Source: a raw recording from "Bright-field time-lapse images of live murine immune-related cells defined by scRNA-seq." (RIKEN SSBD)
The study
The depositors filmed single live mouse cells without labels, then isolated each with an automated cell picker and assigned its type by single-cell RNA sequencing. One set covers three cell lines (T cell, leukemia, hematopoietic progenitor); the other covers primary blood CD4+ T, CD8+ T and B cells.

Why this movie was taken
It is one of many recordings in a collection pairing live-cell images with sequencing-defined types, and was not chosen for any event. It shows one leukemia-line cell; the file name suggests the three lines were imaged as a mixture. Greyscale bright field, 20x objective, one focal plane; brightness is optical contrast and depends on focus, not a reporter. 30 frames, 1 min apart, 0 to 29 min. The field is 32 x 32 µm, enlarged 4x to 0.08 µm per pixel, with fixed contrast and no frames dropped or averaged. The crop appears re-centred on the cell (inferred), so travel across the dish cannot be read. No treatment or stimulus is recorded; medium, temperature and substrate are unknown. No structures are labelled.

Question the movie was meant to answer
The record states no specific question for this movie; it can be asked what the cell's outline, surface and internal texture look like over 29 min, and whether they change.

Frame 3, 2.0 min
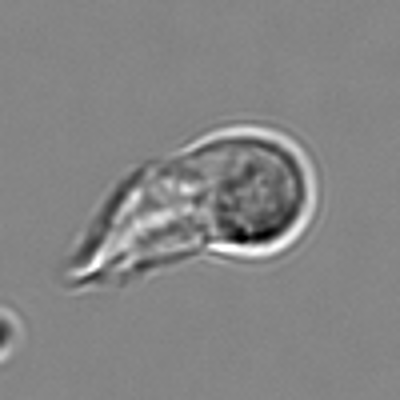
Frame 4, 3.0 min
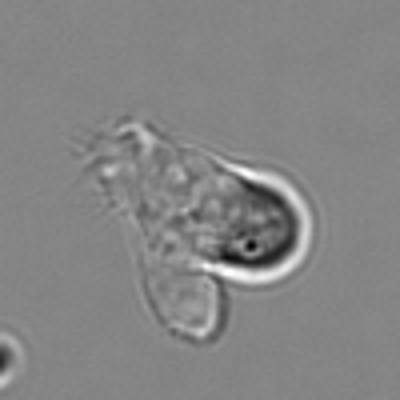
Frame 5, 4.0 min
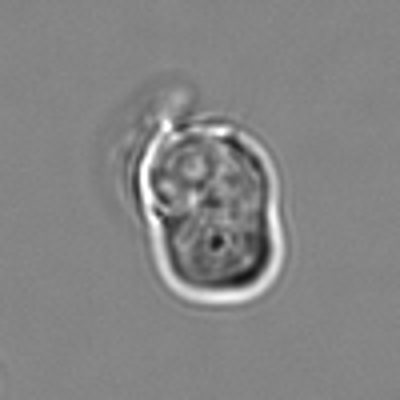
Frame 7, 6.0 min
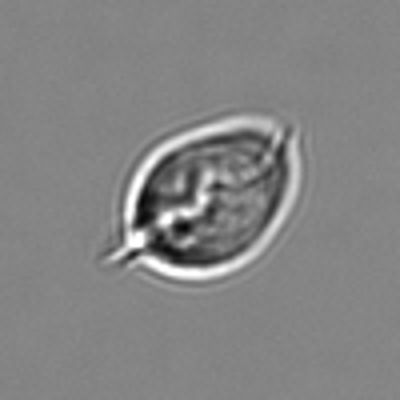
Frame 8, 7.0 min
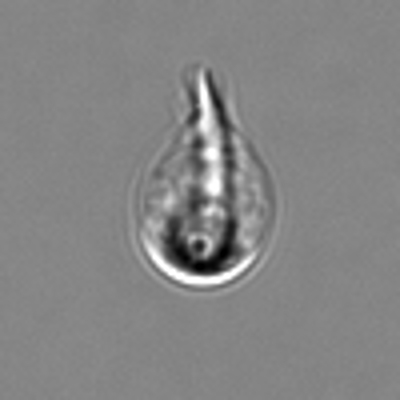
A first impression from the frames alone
Possible out-and-back excursion: the cell leaves toward its ragged end and returns near its starting place in about three minutes. Seen: a particle lies at the same corner of the field at 2-3 and 8 min, is on the other side of the tail's axis, almost directly beyond the cell, at 17 min, and is back near the original corner by 20-22 min. Inference: if it is one stationary particle, the cell moved very roughly 20 µm between 8 and 17 min, toward the side its ragged end faced, then came back at up to about 10 µm per minute between 18 and 19 min. The faint fibres at 17-18 min run from the lobe toward the return side, as expected for tethers left behind and then recoiled along. The notes use the particle only locally and do not join the early and late sightings. Leukocyte migration can reach such speeds, so an active reversal is an alternative to recoil.

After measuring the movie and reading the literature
One leukemia cell strays 28 µm and returns
Faint fixed texture in the background shows that one mouse leukemia cell, after 11 minutes in one spot, moved nearly 30 micrometres away and was back within about 6 micrometres of its starting place by 19 minutes; why it returned could not be tested.

One leukemia cell really left its place and came back; what brought it back cannot be tested here. That would need images seconds apart, the far ends of the fibres and the uncropped field.

The crop follows the cell, so the reader relied on one dark particle. The background gives a second reference: a faint fixed texture that registers between frames. Offsets from 368 of 435 pairs closed all 2737 triangles, and 0 of 200 pairs from different movies passed the same test. With offsets removed, the particle stays within about 1 µm in 14 of 14 sightings and is predicted off-field in the 16 frames without it. It is one stationary object. Re-centring did hide the movement but did not create it, and no frames were averaged or dropped (record).

The cell stays within 4.4 µm of home for 11 minutes, jumps 18 µm in the next, reaches 28-29 µm at 15 min and is within about 6 µm from 19 min to the end. The 15 min peak rests on four links and no particle is in view at 12-16 min; the other positions hold at every threshold tried. The reader's 20 µm and 10 µm per minute were good estimates; the peak and the faster outward step were missed.

Fibre recoil, the reader's suggestion, fits poorly. Steps after the peak are 6.8, 5.4, 5.3 and then 12.8 µm, not fastest first; the first three are oblique to the fibres; and the return is up to 11 µm from the outward path. Recoil remains possible for 1 of 4 return steps.

Crawling with a turn is my choice, at about even odds. The thin, ragged side faces the direction just travelled (cosine 0.51; 0.37 body-weighted), partly a circular measure. Against it, that side does not predict the next step (-0.21; -0.09) and is well off the heading in the largest jump; plate15_3 shows no significant relation. Passive drift is a serious rival: a progenitor cell in another movie moves 169 µm nearly straight, unrelated to its shape.

The near-return may be partly luck, at 3.1% under random headings, for an event chosen afterwards. It appears in 0 of 5 other movies, 1 of 4 leukemia cells overall.

The record reports no tracks, and no paper was found. The nearest paper opened, PMC8173256, has lymphoid-line cells crawling and turning at about 6 µm per minute; speeds above 10 are stated for immune cells (PMC11520405). What is left is a single example of a known kind of movement, and the practical point that travel can be recovered from this crop.

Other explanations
1. Loss of adhesion and passive drift, perhaps still tethered (about 30%). FOR: the cell is rounded at 12 min; the first four steps (144, -21, 171, 161 degrees) lie roughly on one axis, in and out; the largest step is not along the thin side; 1 of 5 other movies (HPC plate9_20) shows nearly straight travel of 169 µm unrelated to cell shape (cosine 0.28, P 0.11 at step start; 0.09, P 0.63 at end). That this is flow is inference. AGAINST: heading turns through more than 90 degrees, and the cell resettles for 10 min.

2. Elastic recoil along fibres (about 15%), the reader's suggestion. FOR: faint fibres run from the rear lobe toward the home side at about 15-18 min and the last large step (-5 to +1 degrees) is roughly on their line, with a spike on that side at 19 min (by eye). AGAINST: steps after the peak are 6.8, 5.4, 5.3 and only then 12.8 µm; recoil from full stretch should be fastest first. The first three are oblique to the fibres, and the path is not retraced. The fibre angle could not be measured: automatic ridge detection found none.

3. Attraction to visited ground (under 5%): one event, no test.

4. Re-centring, stage movement or several particles: excluded at 17-20 min by agreement of particle and texture; very unlikely at 12-16 min.

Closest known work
NEAREST OPENED: PMC8173256 (passages). CEM lymphoblastic T cells on VCAM-1/CXCL12 migrate randomly at 6.19 µm/min; the paper is about directional change. Same: fast crawling and turning of a lymphoid line. Differs: human, coated surface, mean speed. Left as new: only one example of an out-and-back loop in an untreated mouse leukemia cell.

PMC9763939 (opened, passages): B-leukemia and lymphoma lines under agarose; protrusive non-migrating cells inflate track length, so maximum distance is preferred. The excursion here is stated as a distance and repeats with a body-weighted centre.

PMC8257581 (opened, passages): MDCK cells on patterned tracks reverse at the edge of their own footprint. Same: return to visited ground. Differs: epithelial, hours, mostly 1D, repeated oscillation.

PMC11520405 (opened, passages): states immune cells exceed 10 µm/min, so the speed is ordinary.

NOT OPENED (abstracts): PMC5747518 and PMC5647329, intermittent T-cell motility; PMC3656870, monocyte-line tethers on VCAM-1 by AFM.

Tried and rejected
Consecutive-pair registration alone gave false peaks at 12 to 13 (frames; 11,11 instead of 46,33) and, in the narrow band, at 15 to 16; all-pair closure with overlap weighting replaced it and was stable to threshold. Ridge detection found no fibres even where they are visible by eye, so its negative does not count. Thin-side direction as a predictor of the next step: no relation. Plate15_3's dash as the same behaviour: rejected, no return. In plate2_77 only one step exceeded 4 µm, and it went opposite the thin side (cosine -0.97); too few to use.

